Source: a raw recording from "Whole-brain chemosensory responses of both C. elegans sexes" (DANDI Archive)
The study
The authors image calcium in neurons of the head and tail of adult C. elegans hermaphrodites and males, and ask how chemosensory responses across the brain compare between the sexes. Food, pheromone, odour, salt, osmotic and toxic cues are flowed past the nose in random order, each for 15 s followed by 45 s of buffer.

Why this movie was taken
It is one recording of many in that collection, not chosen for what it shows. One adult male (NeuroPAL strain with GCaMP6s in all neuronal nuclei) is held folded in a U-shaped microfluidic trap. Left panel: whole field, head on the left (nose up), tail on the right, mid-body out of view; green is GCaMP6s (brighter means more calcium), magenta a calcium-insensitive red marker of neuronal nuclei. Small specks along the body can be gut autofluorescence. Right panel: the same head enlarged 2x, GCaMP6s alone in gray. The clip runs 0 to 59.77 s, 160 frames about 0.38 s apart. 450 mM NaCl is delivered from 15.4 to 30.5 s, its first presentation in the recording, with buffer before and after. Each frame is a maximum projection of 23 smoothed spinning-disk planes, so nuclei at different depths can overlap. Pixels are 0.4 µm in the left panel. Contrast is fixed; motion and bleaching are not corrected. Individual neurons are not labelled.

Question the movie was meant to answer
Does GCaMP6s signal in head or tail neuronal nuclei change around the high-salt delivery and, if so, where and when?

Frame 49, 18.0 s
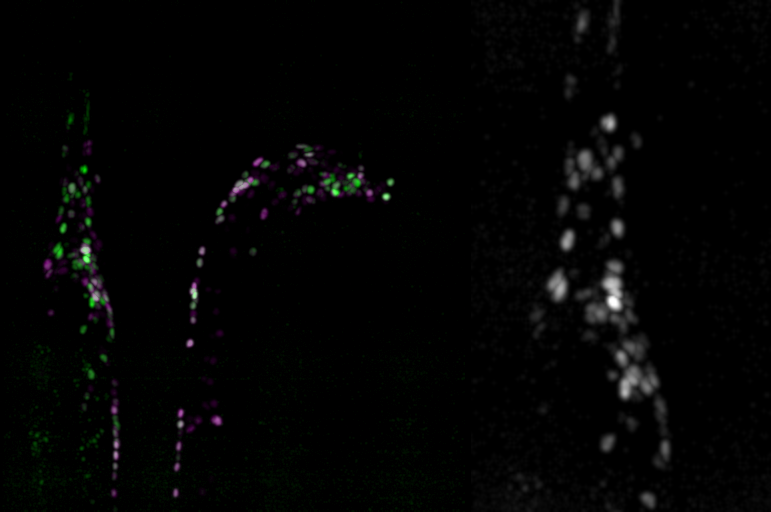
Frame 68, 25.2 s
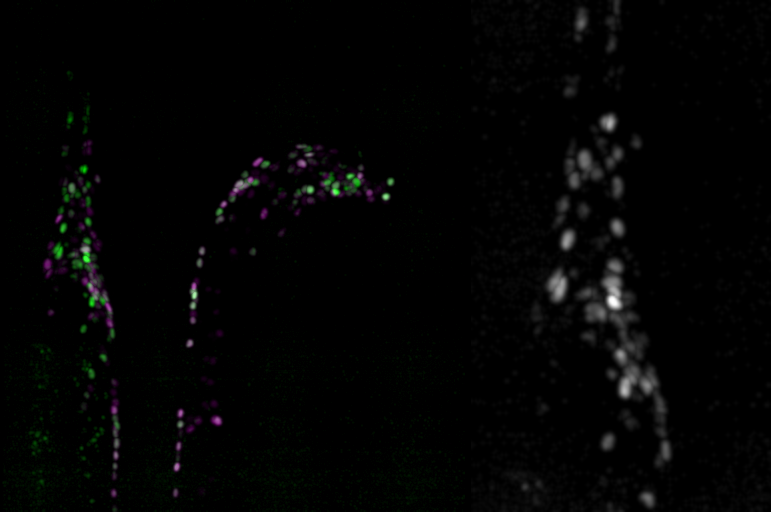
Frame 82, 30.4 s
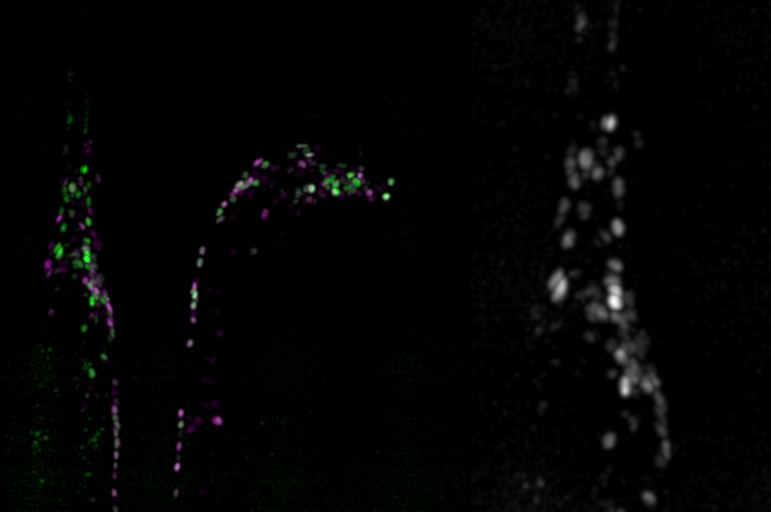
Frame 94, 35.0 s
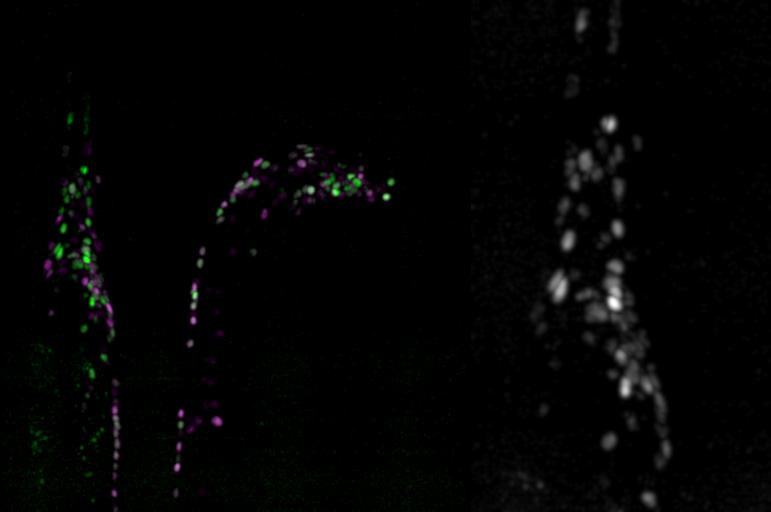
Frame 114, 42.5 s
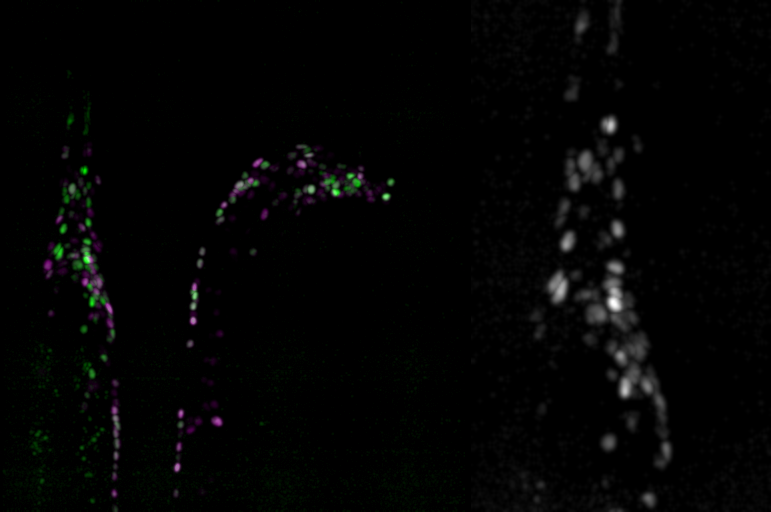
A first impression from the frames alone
The putative reversal set switches off, not on, as high salt arrives. Seen: the head nucleus in front of the brightest one and its cord partners are on a high plateau before salt. They start to fall within about 1 to 2 s of delivery, stay low through salt and for about 20 s of buffer, and return near 50 s. Meanwhile a nucleus behind the bright column responds strongly to the salt. Established: strong osmotic stimuli activate ASH and normally favour reversal through AVA. Inference: if this set is AVA plus A-class motor neurons, the sign is opposite to that expected. Either the names are swapped, or salt ends an ongoing reversal depending on prior state, or the male treats 450 mM NaCl in buffer differently, or the coincidence is chance. The sensory response and the command state go in different directions in the same animal.

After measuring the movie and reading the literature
Worm brain state flips as salt arrives
In one male worm, a linked group of head, body and tail nerve cells goes quiet at about the time strong salt arrives and recovers about 35 seconds later, but many of them seem to start falling before the salt and other worms do not show that salt causes it.

First, what counts against a salt effect. In this one event, 10 of 15 state nuclei begin to fall before the recorded onset of 15.4 s and none clearly after the first clear salt-locked cell at 15.7 s. At the same dose, 0 of 2 other males repeat it cleanly. Tests that would decide the cause (identities, repeated presentations, male buffer switches, valve-to-nose delay) cannot be run on these clips.

What is seen is real. A bright head nucleus, cord nuclei on both limbs of the fold and tail nuclei are high before salt, decay over 10-15 s, stay low through salt and about 20 s of buffer, and return near 50 s, while 16 other nuclei do the reverse. Opposite signs in neighbours and shifts of at most 2.5 px argue against drift, and recovery argues against bleaching.

The colours need care. Magenta, captioned calcium-insensitive, carries the same activity: of 184 nuclei moving in magenta over six movies, 159 correlate with green above 0.7 and 137 vary more in magenta, though 47 vary more in green and the selection favours magenta. I infer that magenta carries most of the calcium signal and green is a mostly static label with about 10% spill; the raw file must confirm it. The salt-locked nucleus behind the bright column is strong in magenta and nearly flat in green.

Could processing produce it? Maximum projection can mix overlapping nuclei, such as (252,86) and (259,87), and smoothing and clipping blur onset times; two fitting windows differ by 1 s or more in some cells. They cannot easily produce a coordinated, opposite-signed change in head, cord and tail. The excerpt is one minute of a longer recording, chosen around the salt, so one coincidence is easily mistaken for a response.

Other movies: one 450 mM male is already low; one shows its sharp-rising set going up from 13.2 s, before salt, then down from 18-22 s; a 100 mM male resembles this clip; a food hermaphrodite leaves a high state at 18-22 s; a buffer hermaphrodite switches at 8-9 s, before the flow change. Switches cluster near onset by one definition (4 of 6, p=0.005) but not another (3 of 6, p=0.19).

Nearest known: opposing AVA and RME groups weakly tied to stimulus onset in trapped worms (PMC13661047). Reversal to hyperosmotic drops is known from forward-moving worms (PMC10050701), so an exit from an already high state would not contradict it. I commit to an ordinary state switch that coincided with salt or was loosely nudged by the flow change (75%). 'Reversal set' remains an inference.

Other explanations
1. Salt ends an ongoing reversal-like state, depending on prior state: about 15%. For: the 100 mM male looks alike, with similar alternation of cord nuclei matched by eye. Against: early breaks in 10 of 15 nuclei; 0 of 2 clean repeats at 450 mM; a look-alike exit with food.
2. Salt-evoked entry into another state through an unidentified pathway, or a pressure/flow artefact of valve switching before the recorded onset: about 7%. For: turning points cluster near onset in 4 of 6 clips by one definition. Against: the other definition does not, and the one buffer clip switches 6 s too early.
3. Motion, focus, bleaching or display artefact: under 3%. Against: opposite signs in neighbouring nuclei, shifts at most 2.5 px, recovery at 50 s.
Separate question, the sign: the set could be forward-promoting (about 30%), in which case its fall is the expected direction. Rise faster than fall (1.61 vs 0.87 in opponents) favours a reversal-type set, but indicator decay produces the same asymmetry, and the same measure is ambiguous in rec_16066976 and rec_16066943.

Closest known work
Nearest: PMC13661047 (opened, passages only). NeuroPAL-GCaMP6s head imaging in trapped worms: AVA and RME clusters are anticorrelated, bistable, long-lasting, weakly correlated with stimulus onset, with dependence on stimulus fluctuations tens of seconds earlier. Same: two opposing slow groups beside ON cells. Different: bacteria not salt, head only.
PMC10050701 (opened, passages only): hyperosmotic solutions, including 0.25 M NaCl in buffer, give avoidance scored as reversal from forward-moving worms. Same: strong salt as an aversive cue. Different: never tests a worm already in a reversal-like state.
PMC8429449 (opened, passages only): ASH calcium responses to NaCl are strong at 300-500 mM and weak at 100-200 mM. Different: no command state.
PMC10617738 (not opened; abstract): turning suppresses touch-evoked reversals; a relative for state dependence.
Left as new: only an example spanning head, cord and tail in a male given salt. No paper found on salt ending such a state, with searches limited to ten.

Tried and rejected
Drift: shifts of set and opposing nuclei at most 2.5 px. Bleaching: recovery and opposite signs exclude it. Saturation: found in magenta; clipped cells timed in green. Colour rendering: R and B identical, green a separate plane. Automatic reversal-set label by derivative shape: clear in main and other2, ambiguous in other3 (1.2 vs 1.31) and other6 (1.15 vs 1.19), where in other6 it picked the group that looks like the opponents, so not used there. Coincidence test: two definitions disagree. Timing fits with two windows disagree by about 1 s or more in some cells.
Tests needed but not possible here: NeuroPAL identities, raw single-plane traces, repeated salt presentations, male buffer switches, valve-to-nose delay. The last two searches were refused.

